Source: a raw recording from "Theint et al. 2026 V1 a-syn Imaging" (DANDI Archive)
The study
Lewy body dementias involve alpha-synuclein aggregates in cortical neurons and impaired visual perception. Thy1-jRGECO1a mice were injected in primary visual cortex (V1) with alpha-synuclein pre-formed fibrils, which seed aggregates, or a control solution, then imaged awake through a cranial window over the following months.

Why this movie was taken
It is one of many recordings of spontaneous or grating-evoked activity. Here the mouse is head-fixed before a black screen, 8 months after injection, with no stimulus events listed; the file does not say which injection it got. Upper layers of V1; depth not given. Left panel: jRGECO1a fluorescence, a red calcium indicator that brightens in neurons and their processes when they fire; it does not report aggregates. Right panel: same field, dF/F against each pixel's 30th percentile in the clip, black 0% to white +66%; faint flickering grain is photon noise. Pixels 1.1 µm. The clip runs 0 to 59.6 s in 150 frames, an excerpt (raw frames 335-934 of 3000, 10 Hz, four averaged per frame, 0.4 s), so fast events are blurred. Frames were rigidly aligned and smoothed; motion in depth remains and bleaching is uncorrected. The picture may be rotated or mirrored.

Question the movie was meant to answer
Which cells or processes show calcium activity without visual stimulation, how often, and is any of it shared across the field?

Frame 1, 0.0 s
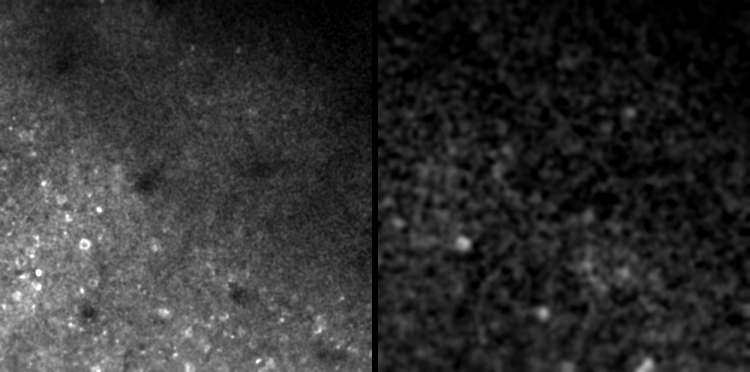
The system is the upper layers of mouse V1, where excitatory pyramidal neurons are embedded in a dense felt of dendrites and axons. In Thy1-jRGECO1a lines the labelled cells are mainly pyramidal (PMC6181368). When such a cell spikes, voltage-gated channels admit calcium, jRGECO1a binds it and brightens within tens of milliseconds, then fades as pumps clear the calcium. In V1 of these lines the signal halves in about 0.11-0.18 s (PMC6181368), so a short burst can come and go within one 0.4 s bin, and a signal lasting a second or more implies continued spiking. With no stimulus listed, activity should come from recurrent cortical input, thalamic drive and arousal or movement. The experiment asks which elements fire, how often and whether together; if this mouse received fibrils, aggregates could alter that firing, but one clip cannot show it.

At present the network is mostly quiet, with a few separate elements raised above their own baselines. The clearest is a ring-shaped soma, its nucleus dark because the indicator carries a nuclear export signal; a second compact, probably somatic source and one at the field's edge are also elevated. Surrounding neuropil shows only weak, patchy signal. Many small puncta bright in raw fluorescence are not raised in dF/F, so they may be resting processes or indicator accumulated in lysosomes, as known for jRGECO1a (PMC4846379). Dark gaps are probably blood vessels; the dim region may reflect poorer optical access, so its silence is uninformative.

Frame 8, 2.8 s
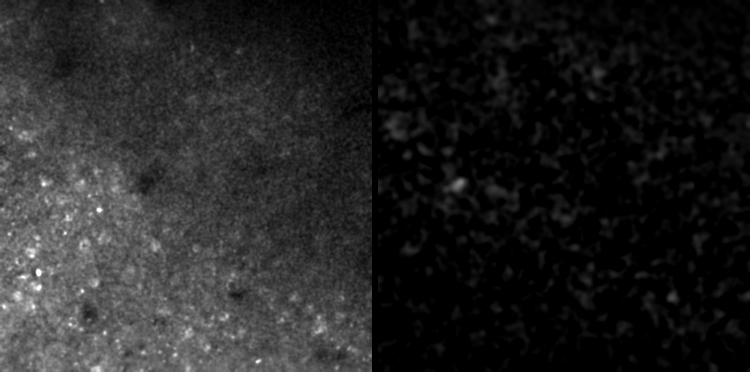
The network keeps firing sparsely, with cells taking turns, around one brief field-wide rise. The ring-shaped soma falls to near its baseline by 0.4 s yet remains visible as a faint ring, which fits the end of a short spike burst. At 1.2 s neuropil brightens across most of the field and a soma-sized source beside the small dark vessel peaks; by 1.6 s neuropil has dropped to less than half of that, as expected from a brief shared input. Within one cluster of bright cell-like profiles, neighbouring elements are raised at 0.8 s, at 1.6 s and at 2.0-2.4 s, so nearby sources are not locked to one another here. A more distant source stays raised from 1.6 s, peaks near 2.4 s and is only weak at 2.8 s, probably firing for about a second.

By 2.8 s dF/F has fallen across most of the field at once, while one compact source already raised at 2.4 s persists. The resting pattern of somata and puncta stays as sharp as before, so reduced shared input to the neuropil is more likely than a movement of the brain in depth.

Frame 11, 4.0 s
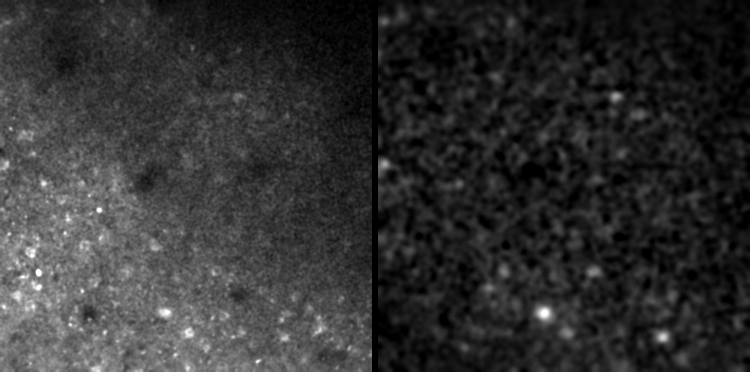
The network moves into a busier spell, but a few separate cells, not the whole field, carry it. Two compact, probably somatic sources about 45 µm apart rise together from 3.2 s and both peak at 3.6 s; one of them is the distant source that had fired until 2.8 s. Common input could recruit them together, but one overlap within 0.4 s bins may be chance. One is then almost gone by 4.0 s while the other remains partly raised, so their bursts probably ended at different moments.

By 4.0 s another soma-sized source, not evident at 3.6 s, is the strongest in the field and also stands out in raw fluorescence, as expected from a fresh spike burst. A weaker distant source stays raised throughout.

The field-wide dip at 2.8 s had reversed by 3.2 s. A signal that halves in under 0.2 s can follow so quick a return of neuropil input, and no change of focus accompanies it.

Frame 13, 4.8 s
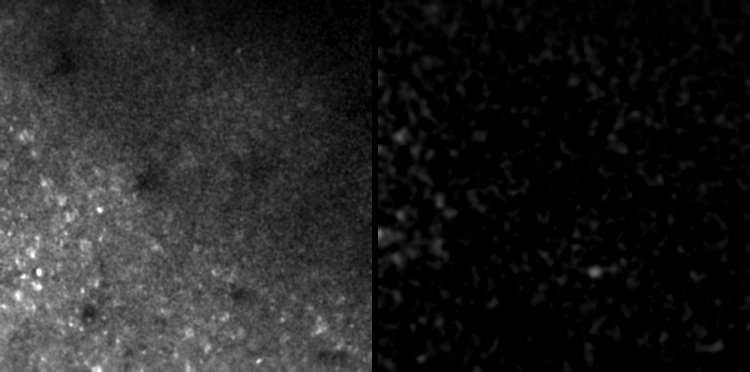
The network passes through one of its broader shared rises and then falls almost silent within one bin. At 4.4 s neuropil brightens over most of the field, the strongest such rise so far, while two compact sources among the densely labelled cells become strong. The soma that led at 4.0 s is already back near baseline, as a brief burst allows, so this shared rise does not simply add to the cells active before it.

By 4.8 s both new sources are lost and dF/F has fallen across nearly the whole field, resembling the dip at 2.8 s. One soma-sized source seen at 4.0 s but indistinct against the bright neuropil of 4.4 s stands out again, so it probably fired on its own schedule. The resting pattern of somata and puncta keeps its usual sharpness through both frames, so waning common input to the neuropil is a better account than movement in depth.

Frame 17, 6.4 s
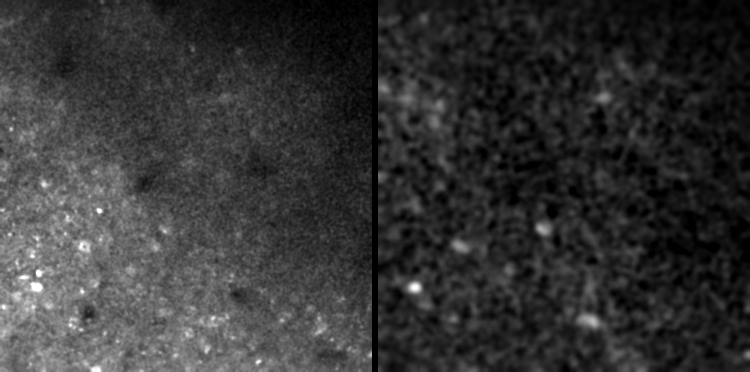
The network goes from a lull back to shared activity. Neuropil dF/F stays low after 4.8 s and is lowest at 5.6 s, when almost no source is raised, although bright somata remain recognisable in raw fluorescence. By 6.0 s several soma-sized sources, spread over more than 100 µm, rise within one or two bins, and neuropil brightens everywhere by 6.4 s, though less than at 4.4 s.

The sources then diverge. One in the dense cluster becomes the strongest and a ring-shaped soma also climbs, while a neighbour of the first and another source fade; an elongated source and a distant one join by 6.4 s. Such mixed courses suggest real spike bursts with different timing and spike number, on top of a shared change.

That shared change is probably the return of common input, perhaps arousal-linked. The dip outlasts that at 2.8 s, and the resting structure stays sharp throughout it, so a pause in neuropil input explains it better than movement in depth.

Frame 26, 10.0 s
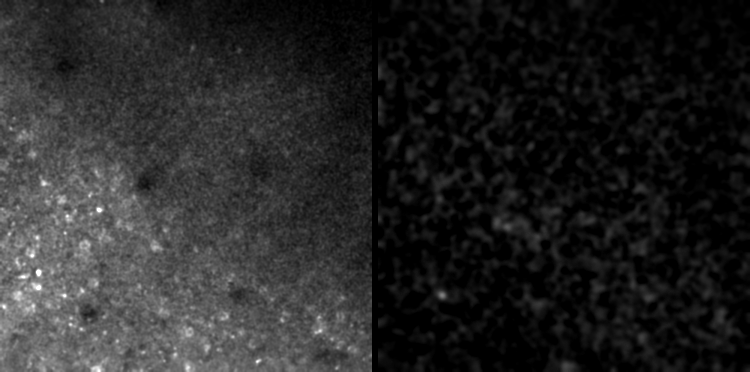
The network returns to sparse, sequential firing over a fluctuating neuropil signal, which then runs down. The group of sources raised at 6.4 s has lost its signal by 7.2 s, yet neuropil climbs to a broad peak at 7.6 s with no very strong soma, so cell firing and the shared background are partly separable. One of that group rises again at 7.6 s, consistent with repeated spike bursts.

A soma-sized source is active at 7.6 and 8.0 s, joined at 8.0 s by another more than 100 µm away. At 8.4 s a soma beside the small dark vessel and a source at the field's edge become strong, and the former is still raised at 9.2 s, longer than one brief burst would last. A different edge source leads at 9.6 s.

By 10.0 s that source has nearly vanished and only a small punctum, perhaps a process, stands out. Neuropil falls over about three bins from 9.2 s rather than at once, which suits waning common input.

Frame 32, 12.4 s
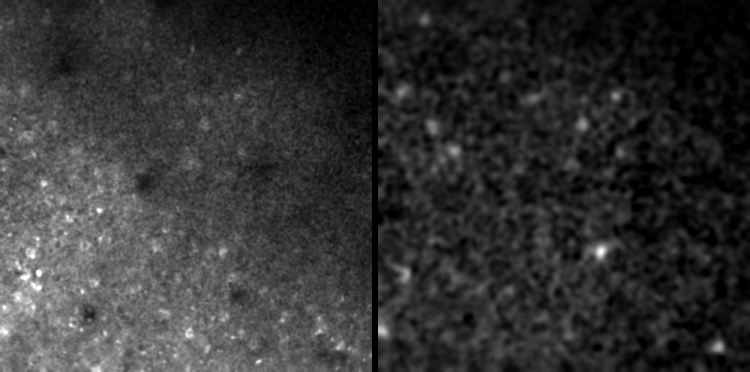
The network moves from scattered, weak activity to a more widely shared rise. Neuropil dF/F only partly recovers after 10.0 s and dips again at 11.6 s, while a few sources in the densely labelled area take turns between 10.8 and 11.6 s. A soma-sized source at the field's edge leads at 12.0 s, joined by at least two weaker ones in the sparsely labelled region. By 12.4 s these two persist, the edge source has partly faded, and several more are raised across most of the field. The strongest was only faintly raised at 12.0 s, as expected if spikes added calcium.

Such staggered courses are consistent with separate cells bursting under common, perhaps arousal-linked, input. One dense-cluster signal is a curved edge rather than a filled soma, probably calcium in the thin shell of cytoplasm around a dark nucleus. The resting structure keeps its usual pattern, so cells entering focus are not needed to explain the co-activity.

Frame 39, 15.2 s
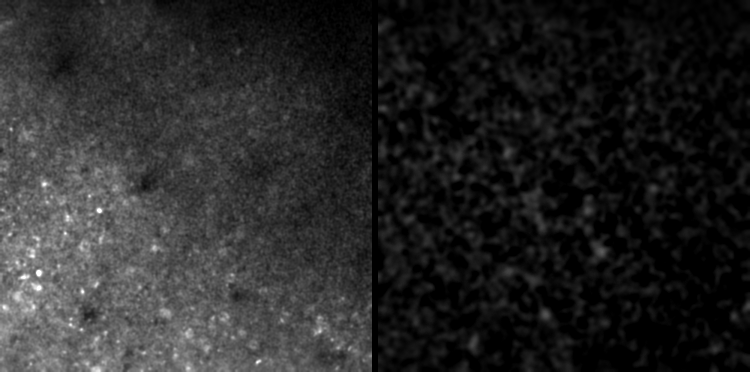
The network reaches its most numerous strong somata so far, then thins to near silence. At 12.8 s two touching profiles in the dense cluster reach the +66% ceiling and brighten in raw fluorescence, where only a curved edge was raised before, so that edge was probably the onset of a burst. A soma-sized source further off also strengthens, and the leading cell of 12.4 s gains an active immediate neighbour. Overlapping bursts under shared input probably explain this, although neuropil is by then already past its 12.4 s peak.

By 13.2 s the dense-cluster pair is lost and neuropil dims across the field; calcium signals in these mice halve quickly enough for a burst to vanish in one bin. The former leading cell and the soma-sized source persist weakly and rise again at 13.6 s, consistent with renewed spiking.

Firing then continues in a few scattered sources, including an edge soma at 14.8 s, with almost none by 15.2 s. Neuropil falls only gradually over this time, as if common input wanes.

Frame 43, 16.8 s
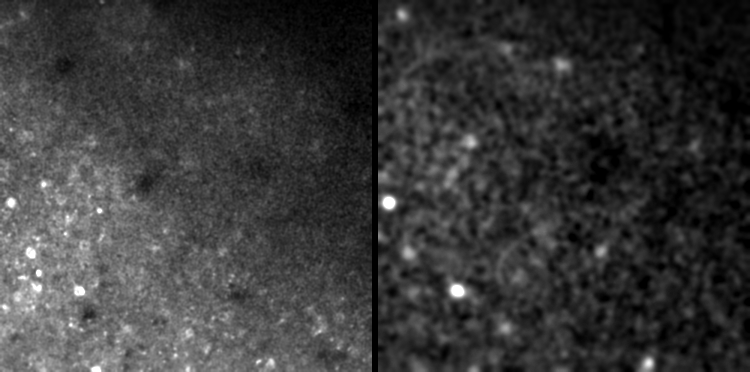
The network drops to its quietest point in several seconds, then swings back into strongly shared activity. A few weak sources raised at 15.6 s are gone by 16.0 s, when neuropil dF/F is low everywhere. By 16.4 s neuropil has brightened across the field, and at 16.8 s it reaches one of the largest rises so far. A compact, probably somatic source at the edge of the densely labelled area is already strong at 16.4 s and reaches the +66% ceiling by 16.8 s. A second cell more than 100 µm away, the soma beside the small vessel, goes from faintly raised to the ceiling within one bin. Both also brighten in raw fluorescence, as expected from spike bursts with staggered onsets, while a third source between them stays moderately raised.

Weaker sources appear as far away as the poorly labelled region. This repeats the dip and rebound of 5.6-6.4 s, suggesting common, perhaps arousal-linked, input. The resting structure is unchanged from lull to peak, so movement in depth is not needed.

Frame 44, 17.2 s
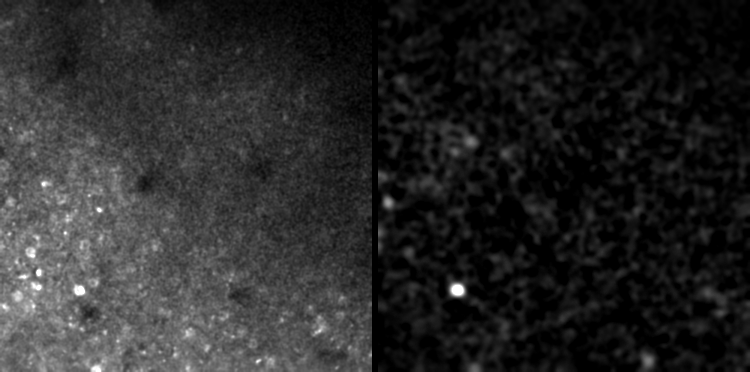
The shared activity collapses within one bin, while one neuron keeps a high calcium load. The soma beside the small dark vessel profile in the densely labelled area stays at the +66% ceiling and bright in raw fluorescence; since calcium signals in these mice halve in under 0.2 s, it has almost certainly kept spiking, though the ceiling hides whether its calcium is rising or falling. The other very strong soma, at the field's edge, falls to a moderate level in dF/F and to a faint profile in raw fluorescence, as a burst that has just ended would. The source between them nearly disappears, and most distant ones fade, though a few remain weakly raised.

Neuropil darkens almost everywhere at the same time, by about two thirds, as if common input had been brief. The resting structure stays sharp, so the collapse is better explained by the end of that input than by movement in depth, and the persistent soma probably has its own drive.

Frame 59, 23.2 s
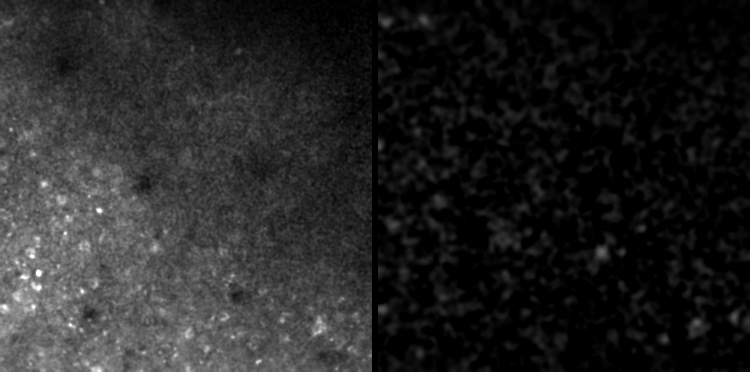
The network settles back into sparse firing over modest, brief shared rises. The soma that stayed at the ceiling at 17.2 s remains there or just below it to 18.0 s, is only partly raised by 18.4 s and near baseline by 19.2 s. Calcium alone would have cleared sooner, so this cell probably kept spiking for more than a second after the shared event, while neuropil rose again only briefly at 17.6 s.

At 18.4 s a soma in the sparsely labelled region, the cell that led at 12.4 s, is strongest and also brightens in raw fluorescence. It is weak at 19.2 s, raised again at 21.2 s, indistinct at 22.4 s and weakly raised at 23.2 s, probably repeated bursts of decreasing size.

Around 20.0 s neuropil brightens modestly while an edge soma reaches the ceiling and several weaker sources rise far from it, consistent with brief common input. As that fades, the soma beside the small vessel fires again at 20.8 s. A diffuse patch, perhaps local neuropil or an out-of-focus cell, appears at 21.2 and 22.4 s. Neuropil is lowest at 22.0 s, and by 23.2 s few sources remain.

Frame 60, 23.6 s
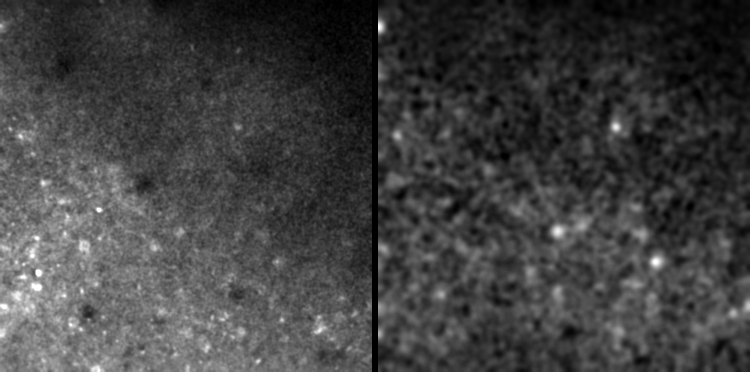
The network swings from a lull into its largest shared rise so far within one bin: fluorescence averaged over the field jumps by about 15%. Three compact, probably somatic sources outside the densely labelled cluster, each more than 100 µm from the others, become strong together, as does one at the field's edge. The soma raised at 23.2 s is meanwhile no longer distinct, and the dense cluster adds few strong somata, so cells are recruited selectively even though the neuropil rise is general.

Neuropil brightens over nearly the whole field, probably because common, perhaps arousal-linked, input returns; in mouse V1, stimulus-independent neuropil signals are known to be far more coherent over such distances than those of single cells (PMC5519560). The resting structure departs slightly from its usual pattern here, so a small tissue movement may accompany the event, as body movement would produce, but it is too slight to account for a rise this large.

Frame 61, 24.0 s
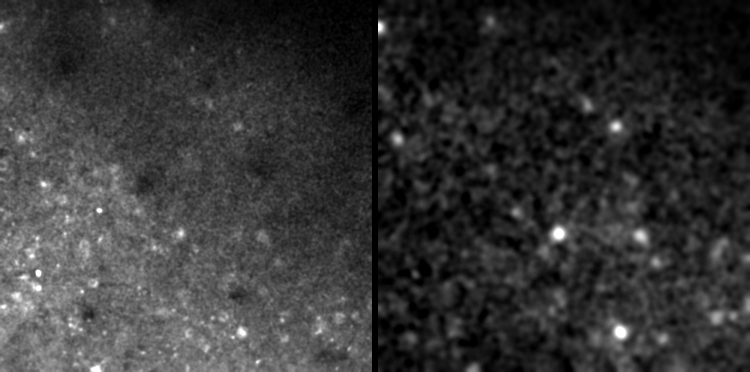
The network's individual somata strengthen as the shared neuropil signal begins to subside. One of the three strong cells of 23.6 s reaches the +66% ceiling and brightens in raw fluorescence, and the most distant of them stays strong, so both probably kept spiking. The third falls to a weak signal within one bin, while a cell about 35 µm away climbs from faintly raised to strong. Another soma more than 100 µm away, not distinct before, reaches the ceiling and becomes bright in raw fluorescence, as expected from a fresh burst. Weaker sources also appear or strengthen at scattered sites, but the dense cluster contributes little. More separate sources are now raised than at any earlier moment.

Neuropil dims by about a third yet is still well above its usual level. Somata peaking one bin after the neuropil suggest that the shared input arrives first and selected cells burst during or just after it, though one event in 0.4 s bins cannot establish that order. A small tissue movement may persist, but it would not make widely spaced cells brighten against a falling background.

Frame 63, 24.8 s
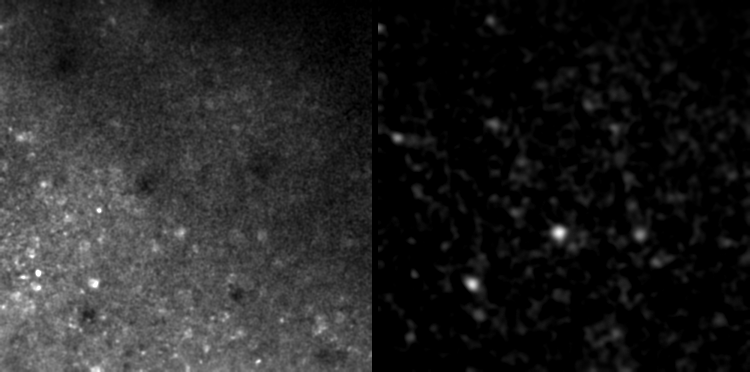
The network's shared activity fades while a few neurons carry on, each on its own schedule. One of the two somata at the +66% ceiling at 24.0 s stays there at 24.4 s and is only somewhat weaker at 24.8 s, so it probably keeps spiking for about a second. Two somata about 35 µm apart are strong together at 24.4 s; one of them had been strong at 23.6 s and weak at 24.0 s, so it fired twice in a second. By 24.8 s that one is almost lost and the other moderate. A soma near the small vessel in the densely labelled area rises at 24.4 s and stays strong at 24.8 s against falling neuropil, so it fires late in the event. It lies almost 20 µm from the soma that outlasted the event at 17.2 s and is a different cell.

The other ceiling-level soma drops to a weak signal within one bin, as expected when a burst ends. By 24.8 s neuropil is low nearly everywhere, about 1.2 s after its peak, as if the common input had ended; a slight tissue movement may still be present.

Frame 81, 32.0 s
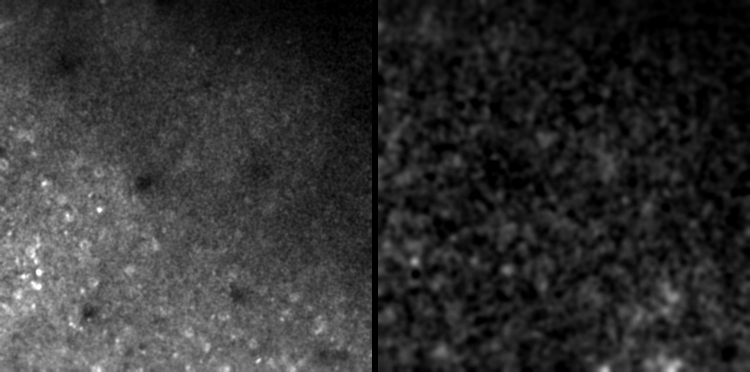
The network first keeps single somata firing after the shared event, then alternates lulls with brief firing by changing sets of cells. At 25.2-25.6 s neuropil is low, yet four sources spread over more than 100 µm are strong, including one of the strong somata of 24.8 s, which therefore kept spiking. By 26.0 s most are gone or barely raised, neuropil is nearly absent, and one soma near the field's edge is still strong and bright in raw fluorescence, so it probably fired on its own.

At 27.2 s neuropil returns with several sources, including a ring-shaped soma and two strong cells far from it; at 29.6 s a largely different set is active, and at 31.2 s two more somata, one of them beyond the mid-field vessel, lead. Neuropil is diffusely raised with few distinct somata at 28.4 s and, apart from edge sources, at 32.0 s, perhaps reflecting axons and dendrites of cells outside this plane.

At 30.8 s only part of the field dims, which suggests regional input, though tilting tissue is not excluded. By 32.0 s a punctum carries a bright-dark pair, suggesting slight residual sideways displacement.

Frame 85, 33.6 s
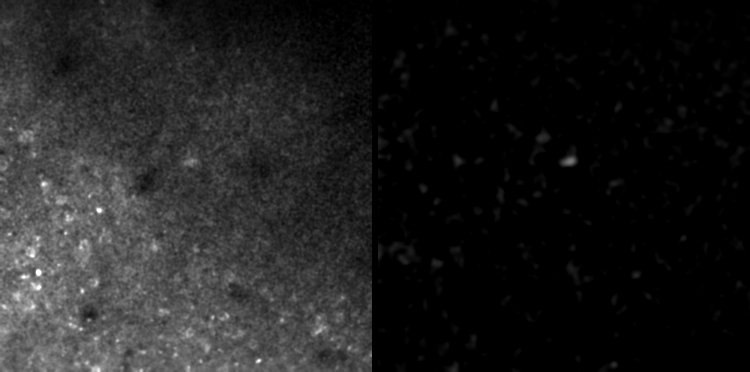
The network fires in sequence as its shared neuropil signal runs down, ending in one of the deepest lulls so far. At 32.4 s three neighbouring sources near the field's edge lead, with weaker cells in the dense cluster. A soma at the margin of the densely labelled area then brightens in dF/F and raw fluorescence at 32.8 s, with others at the edge, but is nearly lost one bin later, as a brief burst would be. By 33.2 s a soma beyond the mid-field vessel, in sparsely labelled tissue, is raised while neuropil dims unevenly.

At 33.6 s neuropil dF/F is almost absent, yet that soma stays moderately raised and visible in raw fluorescence, so it probably fired on its own schedule. The fall takes two bins, which suits waning common input. The resting structure was slightly displaced while neuropil was high, up to 32.8 s, and is back to its usual pattern in the lull, so the lull itself is not a loss of focus.

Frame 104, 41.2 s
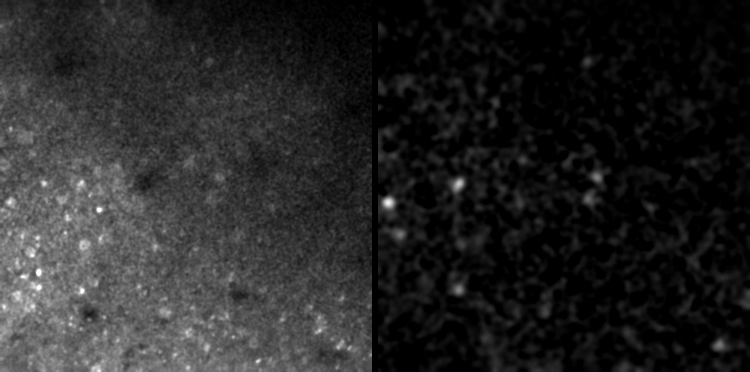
The network rebounds, falls nearly silent, then rebuilds with different cells rather than one repeating ensemble. At 34.8-35.2 s neuropil rises over most of the field and a ring-shaped soma in the dense cluster brightens in dF/F and raw fluorescence, reaching its peak at 35.2 s. By 36.0 s both are near baseline, in one of the deepest lulls of the recording so far. At 36.8 s a brief rise, strongest in one part of the field, brings two strong somata far apart.

A soma at the field's edge stays at or near the +66% ceiling from 37.6 to 38.4 s with little neuropil signal, weakens from 38.8 s and is faint by 40.0 s. Calcium clears within a fraction of a second in these mice, so this cell probably spiked repeatedly for over two seconds. At 40.0 s the soma beyond the mid-field vessel that outlasted the 33.6 s lull is raised again, and at 40.8 s the soma beside the small vessel leads, so both fire repeatedly.

By 41.2 s the former has faded, while two sources near it and several in the densely labelled area are active.

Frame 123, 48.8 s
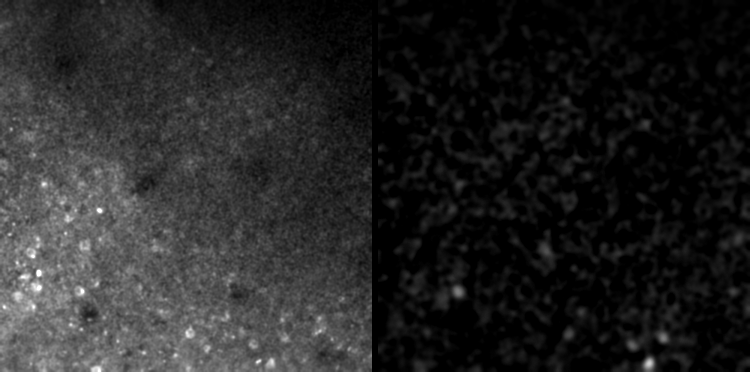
The network fades to near silence, returns as one shared event, then passes activity to other cells. At 42.4 s neuropil is diffusely raised, a soma in the dense cluster is bright in dF/F and raw fluorescence and an edge source is stronger still. By 43.6 s little neuropil signal remains, most of it in the densely labelled part, and by 44.8 s almost everything is quiet. Waning input would explain this; the resting structure is unchanged.

A dense-cluster cell fires alone at 45.6 s and a few cells lead the recovery at 46.4 s. By 46.8-47.6 s the dense-cluster soma of 42.4 s and a touching neighbour, a soma beyond the vessel and others far away are strong as neuropil rises, so common input probably recruits them. Most of these have faded by 48.8 s, after a nearly silent bin at 48.4 s.

The soma beside the small vessel is already raised at 46.8 s, as the event begins, is indistinct at 47.6 s and is raised again at 48.8 s with three near the field's edge. It therefore fires on both sides of the shared event rather than at a fixed delay after it.

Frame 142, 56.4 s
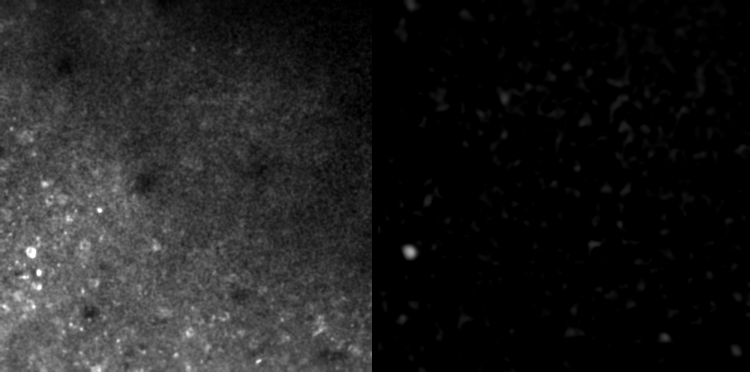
The network passes through scattered firing and several lulls, one of them the deepest so far, ending with one neuron active on its own. The soma beside the small vessel reaches the +66% ceiling at 49.2-49.6 s as neuropil rises broadly at 49.6 s, is weaker at 50.0 s and raised again at 51.2 s, so it fires repeatedly. By 51.2 s cells in the dense cluster, a field-edge soma and others far apart are also raised, but these are lost by 52.8 s. Different sources, with broad neuropil, appear at 53.6-54.0 s.

Neuropil then collapses, and at 54.8 s no source is raised and fluorescence averaged over the field is the lowest yet. Bright somata keep their usual sharpness in raw fluorescence, so this looks like a pause in network input rather than lost focus; part of its depth reflects a slow decline in baseline, about 5% over the recording, perhaps bleaching.

At 55.6 s a soma at the field's edge fires. At 56.4 s neuropil is nearly absent, yet a dense-cluster soma, not raised at 55.2 s, is strong in dF/F and bright in raw fluorescence, probably a fresh burst.

